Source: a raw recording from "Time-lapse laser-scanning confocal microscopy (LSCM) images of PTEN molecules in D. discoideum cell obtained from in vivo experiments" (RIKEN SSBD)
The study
The collection holds two unrelated live-cell confocal recordings used as real references for a fluorescence microscopy simulator (Watabe et al. 2015). This is a real recording of bulk fluorescence, not a simulation or single-molecule imaging.

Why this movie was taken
It is the ERK example. One living rat PC12 pheochromocytoma cell stably expressing mEGFP-ERK2, on a poly-L-lysine coated coverslip, was serum-starved for 16 h and stimulated on the microscope with 5 ng/ml EGF, at room temperature. When EGF was added relative to the first frame is unknown. Grey is mEGFP-ERK2 fluorescence: it reports where the kinase is, not its activity directly. There is no separate nuclear marker. Single panel, one laser-scanning confocal section (Nikon A1, 60x), so changes in focus or cell shape may alter what is seen. 31 frames, 1 min apart (0 to 30 min); the interval is from the paper's methods, assuming consecutive frames, with no timestamps. Field 18.6 µm wide; 0.207 µm source pixels enlarged 5x without interpolation. Fixed linear contrast; no smoothing or bleaching correction applied here.
Question the movie can be used to ask: does the distribution or brightness of mEGFP-ERK2 in this cell change over the recording, and if so, when and where?

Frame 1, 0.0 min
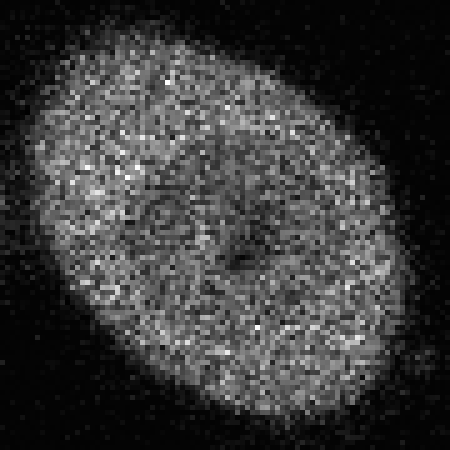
This PC12 cell carries ERK2, the last kinase of the Ras-Raf-MEK-ERK cascade, mostly in its cytoplasm, which is what a serum-starved cell with little growth-factor signalling should do. The mEGFP-ERK2 fills the rounded cell body, with a brighter cytoplasmic rim and a central region about one fifth dimmer. That region is probably the nucleus, though no marker confirms it, and the darkest patch within it may be a nucleolus, which generally holds little ERK. The centre is far from empty: the tagged kinase, near 70 kDa, is too large to slip freely through nuclear pores, but ERK2 binds pore proteins and shuttles even at rest (PMC2585810). Pixel-to-pixel speckle is mostly photon noise, so single bright pixels are not ERK clusters.

In other work, resting ERK2 is held in the cytoplasm partly by binding MEK. EGF activates its receptor and, through Ras and Raf, MEK; MEK phosphorylates ERK2, which releases it, and part of the pool enters the nucleus to act on transcription factors. In PC12 cells EGF usually gives a brief response, whereas NGF sustains it and drives differentiation.

The experiment asks whether EGF shifts ERK2 between these compartments. This frame looks like a resting or barely responding cell, but the time of EGF addition is unknown, and location alone does not report activity.

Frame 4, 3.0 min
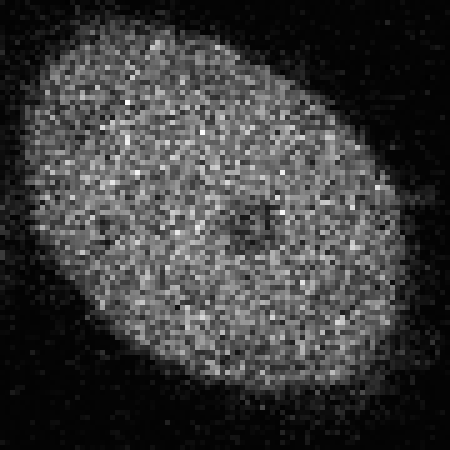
The cell is now redistributing ERK2 from cytoplasm into its presumed nucleus, the change expected once EGF signalling reaches MEK. At 1 min the centre was still clearly dimmer than the cytoplasmic rim; by 2 min that difference had shrunk, and by 3 min the centre matches or slightly exceeds a now dimmer rim. Opposite changes in the two regions fit transfer of an existing pool; new synthesis would be too slow. Probably MEK has phosphorylated ERK2 and let go of it, so more passes through nuclear pores and is retained by nuclear partners.

The dark patch persists while its surroundings brighten, which supports its being a nucleolus that excludes ERK2 and argues that the section still cuts the nucleus. The cell outline has shifted slightly, so a small focus or shape contribution remains possible. The timing suggests that EGF was already acting near the start, but the location change does not itself measure kinase activity.

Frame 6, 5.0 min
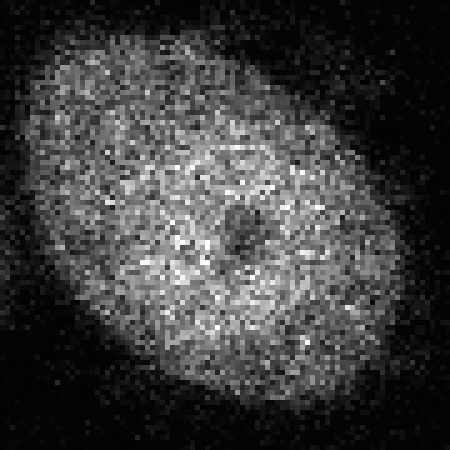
ERK2 has now accumulated in the presumed nucleus, reversing the starting distribution. By 4 min a rounded central region stands out about 1.5-fold above a dimmer cytoplasm, and by 5 min the excess is about 1.6-fold, so the steepest step fell between 3 and 4 min.

Release from cytoplasmic anchors such as MEK would by itself let ERK2 spread towards equal concentrations. Organelles exclude it from part of the cytoplasm, so a slight nuclear excess could still be simple equilibration. The larger excess seen here suggests added nuclear retention or faster import, probably of phosphorylated ERK2. The cytoplasm still holds plenty, so only part of the pool has moved.

The nucleolus-like patch remains dark inside the brightened region, which strengthens the nuclear identification. The cell also begins to push a faint, thin process and then a diffuse haze beyond one flank at 4 to 5 min. These are probably thin ruffles or protrusions, which EGF drives in other cells (PMC9012786), though nothing here ties them to EGF. Focus or shape may contribute a little, but neither readily explains the progressive reversal around the same patch.

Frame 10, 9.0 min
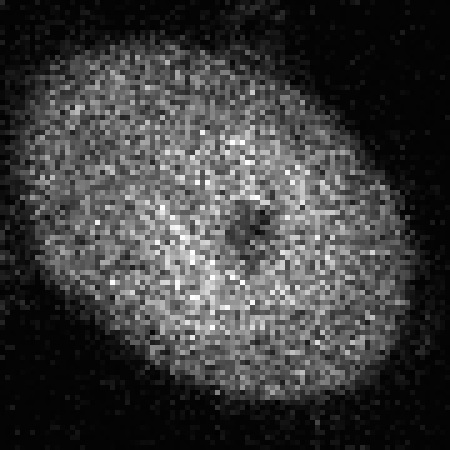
Nuclear accumulation of ERK2 reaches its height and then starts easing. The presumed nucleus stands about 1.75-fold above the cytoplasm at 6 to 7 min, 1.66-fold at 8 min and still 1.5-fold at 9 min. Compared with the first minute, the cytoplasm has lost about a fifth of its signal at the peak while the nucleus has gained about three quarters. Those changes balance if the nucleus is roughly a quarter of the combined volume, which is plausible for this cell, so redistribution of the existing pool can account for the whole rise.

A plateau need not mean that traffic has stopped: ERK2 probably keeps shuttling through nuclear pores, with import and export near balance. In the softening that follows, phosphatases may be removing ERK2's phosphates faster than MEK replaces them, weakening nuclear retention and letting ERK2 return to MEK and other cytoplasmic anchors. That would fit the brief EGF response known in PC12 cells.

The nucleolus-like patch stays dark and similar in size, at about half the nucleoplasm's brightness, so the section has probably not left the nucleus. The cytoplasm brightens as the nucleus dims, which bleaching would not produce. Faint protrusions keep changing along the cell's flank at 6, 7 and 9 min.

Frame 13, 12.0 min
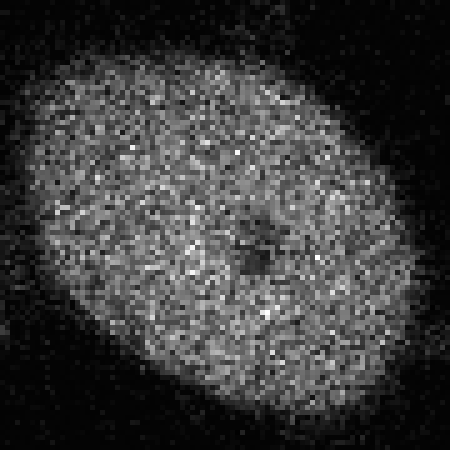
The cell continues to lose its nuclear excess of ERK2, though it has not yet lost all of it. The presumed nucleus is about 1.4 times as bright as the cytoplasm at 10 min, 1.3 times at 11 min and still 1.2 times at 12 min. The cytoplasm does not dim in step but brightens slightly, which argues against bleaching as the main cause and favours ERK2 returning through the nuclear pores.

Probably receptor and Raf-MEK signalling are weakening through negative feedback while phosphatases strip phosphate from ERK2, so less is held in the nucleus and more rebinds MEK in the cytoplasm. The decline is more gradual than the rise: half of the gain is gone by about 11 min, some 4 min after the peak. An excess of a fifth is far from the starting state, when the nucleus was dimmer, and the fall does not show that ERK2 is inactive.

The dark patch persists with a slightly altered shape and position and the same depth relative to its surroundings, so the section still cuts the nucleus at a similar level. Faint, changing protrusions remain along the cell margin at 10 to 12 min.

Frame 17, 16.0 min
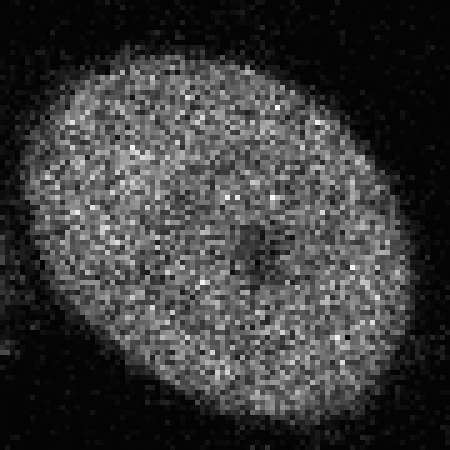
The cell has moved ERK2 back out of its presumed nucleus and is just tipping into a cytoplasm-weighted distribution. A nuclear excess of about 9% remains at 13 min, the two compartments are even at 14 to 15 min, and by 16 min a broad centre is about 7% dimmer than the cytoplasm. That is well short of the deficit of about a fifth at the start, so the return is not finished.

Passing below equality matters: loss of nuclear retention alone would tend to level the concentrations, so a nuclear deficit suggests that cytoplasmic anchoring has resumed. Probably dephosphorylated ERK2 is rebinding MEK. MEK's export signal could help keep ERK2 out, but other work suggests that the bulk exit from a loaded nucleus is mainly reversible diffusion through the pores, with MEK-carried export mattering more at rest (PMC2585810). The nucleolus-like patch now stands out less because the nucleoplasm around it has dimmed, while the cytoplasm brightens, which bleaching alone would not produce.

One end of the cell has rounded up as its margin pulled in, and the flank protrusions have faded, so altered thickness or focus may add slightly to the cytoplasmic brightness. The return fits a transient EGF response, but location still does not prove that ERK2 is inactive.

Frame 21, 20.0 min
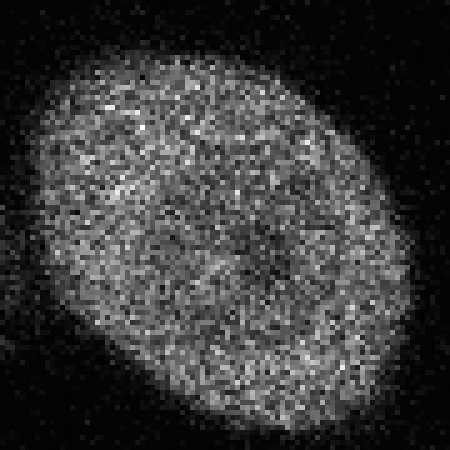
The cell is still completing the return of ERK2 to its cytoplasm, though most of the return was over by 16 min. From 17 to 20 min the presumed nucleus stays dimmer than the surrounding cytoplasm, and its deficit deepens slowly from about 7% at 16 min to about 14% at 20 min, compared with roughly a fifth at the start. The step between any two frames is close to the noise, but the trend over the interval is not.

This slow tail probably reflects continued shuttling in which MEK binding and export increasingly outweigh entry. No second nuclear wave appears, although in other work some cells show repeated ERK pulses. If EGF is still in the medium, which the record does not say, this would suggest that the pathway has adapted, probably through receptor internalisation and negative feedback on Ras-Raf signalling.

The nucleolus-like patch is clear at 17 min but shallower at 20 min even relative to the dim nucleoplasm. Through the earlier rise and fall it kept a steady half of the nucleoplasm's brightness, so this is more likely a small shift of the section or of the nucleolus than an effect of low nuclear ERK2. Such a shift would not make the nucleus look dimmer.

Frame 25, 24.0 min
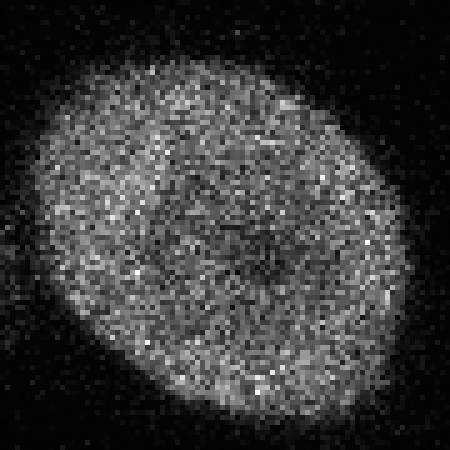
The cell finishes restoring its cytoplasm-weighted ERK2, with no second nuclear wave up to 24 min. The presumed nucleus stays dimmer throughout, and from 22 min its deficit reaches about 16 to 19%, essentially the starting value, which is why its border with the cytoplasm is easier to trace. This last small step probably reflects completed cytoplasmic re-anchoring; the nuclear profile is about as wide as at the start, so a different cut through the nucleus is a less likely cause. With the cytoplasm as bright as at the start, there is no sign that ERK2 is being lost or that bleaching dominates.

The nucleolus-like patch remains shallower than it was before 20 min, at about two thirds of the nucleoplasm's brightness instead of half. A second dim patch, just inside the opposite edge of the nucleus, becomes discernible at 23 to 24 min. Together these suggest that the section or the nucleus has moved slightly, so that the first nucleolus is cut less centrally and perhaps a second one has come into view.

The cell has also become a little rounder as its ends draw in. In other work, EGF remodels cortical actin within minutes, but one cell without an unstimulated control cannot tie this shape change to EGF or ERK.

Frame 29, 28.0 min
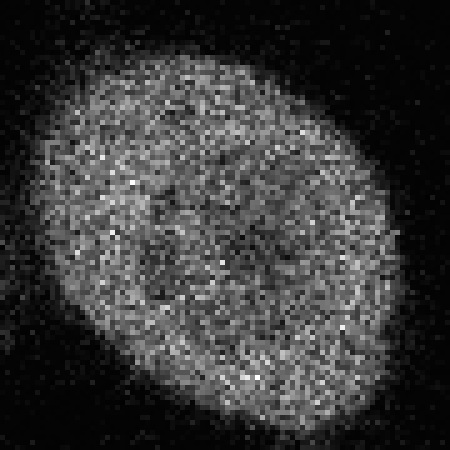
The cell holds ERK2 in the cytoplasm-weighted state it had regained by about 22 to 24 min, and no second nuclear wave appears. The presumed nucleus stays 15 to 20% dimmer than its surroundings through 28 min. Its contrast varies only slightly between frames, so continued shuttling, with MEK anchoring and export offsetting entry, remains the likeliest explanation for the steady pattern.

The nucleolus-like patch is still visible from 25 to 28 min, with only noise-level variation. The second dim patch persists through the same frames. It lies inside the nuclear edge, so another nucleolus is likelier than an ERK2-poor organelle beside the envelope, although a marker would be needed to tell.

The margin remains mobile: a faint process projects from one shoulder at 26 to 27 min and is only a diffuse haze at 28 min. This is probably a thin, short-lived protrusion filled with ERK2-containing cytoplasm. The cell looks slightly more elongated by 28 min, so the earlier rounding was not a steady trend.

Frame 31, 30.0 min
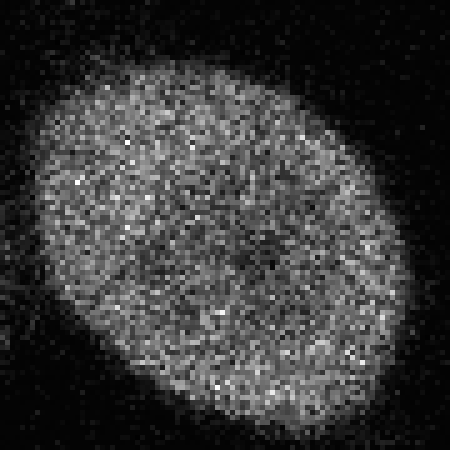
The cell ends the recording with ERK2 still weighted to its cytoplasm and no sign of a second nuclear wave. At 29 and 30 min the presumed nucleus remains about a fifth dimmer than the surrounding cytoplasm, with no change beyond frame-to-frame variation. The nucleolus-like patch is still discernible, so the section still cuts the nucleus. The second dim patch inside the nuclear edge also persists, as a second nucleolus would.

Over 30 min the cell therefore shows one nuclear pulse of ERK2: entry fastest from 2 to 4 min, a peak of about 1.75-fold at 6 to 7 min, equality again at 14 to 15 min, the starting ratio by about 22 to 24 min, then stability to the end. A fast rise with a slower fall probably reflects quick release from MEK followed by dephosphorylation and re-anchoring as upstream feedback takes hold. Cytoplasm that stays as bright at the end as at the start argues against bleaching or ERK2 degradation as the cause. Confirming that EGF drove the pulse would need an unstimulated control, and an activity reporter or phospho-ERK staining would be needed to show when ERK2 was active.

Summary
This PC12 cell keeps ERK2 mainly in its cytoplasm, sends part of it into the presumed nucleus once, then brings it back. At 0 min the nucleus is about a fifth dimmer than the cytoplasm. Entry is fastest from 2 to 4 min, with the steepest step between 3 and 4 min, and nuclear excess peaks near 1.75-fold at 6 to 7 min. It eases from 8 min, is still 1.5-fold at 9 min and 1.2-fold at 12 min, and reaches equality at 14 to 15 min. A slow tail restores the starting ratio by about 22 to 24 min, and this holds to 30 min.

In other work, EGF acts through Ras, Raf and MEK; phosphorylated ERK2 leaves its cytoplasmic anchors, passes through nuclear pores and binds nuclear partners. Phosphatases and feedback then end the signal. Here, the nuclear excess probably reflects added retention or faster import, and the later deficit renewed cytoplasmic anchoring, with MEK-carried export perhaps helping. These steps are inferred, since mEGFP-ERK2 reports location, not activity.

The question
The movie answers clearly that ERK2's distribution changes, far beyond noise. At the peak the cytoplasm has lost about a fifth of its signal while the nucleus has gained about three quarters, which balances if the nucleus is roughly a quarter of the combined volume, so transfer of an existing pool is enough. Brightness of the whole section changes little: it rises about 7% at 5 min, probably because the section samples the nucleus more heavily than the whole cell does, and ends about 3% below the start. That small loss could be bleaching, focus or shape. Nuclear identity rests on the dark nucleolus-like patch and the stable outline of the region. A small shift of the section near 20 to 23 min is likely, but cannot explain the pulse. Whether EGF caused the pulse, and its delay after EGF, remain unanswered because there is no unstimulated control or known addition time.

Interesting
1. ERK2 enters faster than it returns: most of the rise takes about 3.5 min and most of the fall about 9 min, with a tail beyond. Waning upstream signalling or dephosphorylation may set the return. Slower pore transit may add to it, since in NGF-differentiated PC12 cells ERK2 exchanges across the envelope in about 3 min when stimulated but about 10 min at rest (PMC2585810). The asymmetry is fairly certain in this cell, the cause is not. Photobleaching nuclear mEGFP-ERK2 during rise and fall, with an ERK activity reporter, would separate these.

2. Faint processes and haze extend beyond one flank from about 4 to 12 min, while ERK2 is in excess in the nucleus, and have largely faded by 15 to 16 min; another brief process appears from a shoulder at 26 to 27 min, without a nuclear pulse. The cell may extend thin ruffles during the response. That the protrusions exist is moderately certain; a link to EGF or ERK is not, and focus could contribute. Membrane and actin markers, with and without EGF or a MEK inhibitor, would test it.

3. The nucleolus-like patch is not closed to ERK2: it keeps about half of the nucleoplasm's brightness both at rest and at the peak, so its own signal rises and falls with the pulse. A fixed share suggests limited accessible space or few binding sites, not a regulated barrier, although blur from nucleoplasm above and below would look similar. The steady ratio up to about 19 min is fairly certain, identity less so. A nucleolar marker and free mEGFP would separate specific exclusion from crowding.

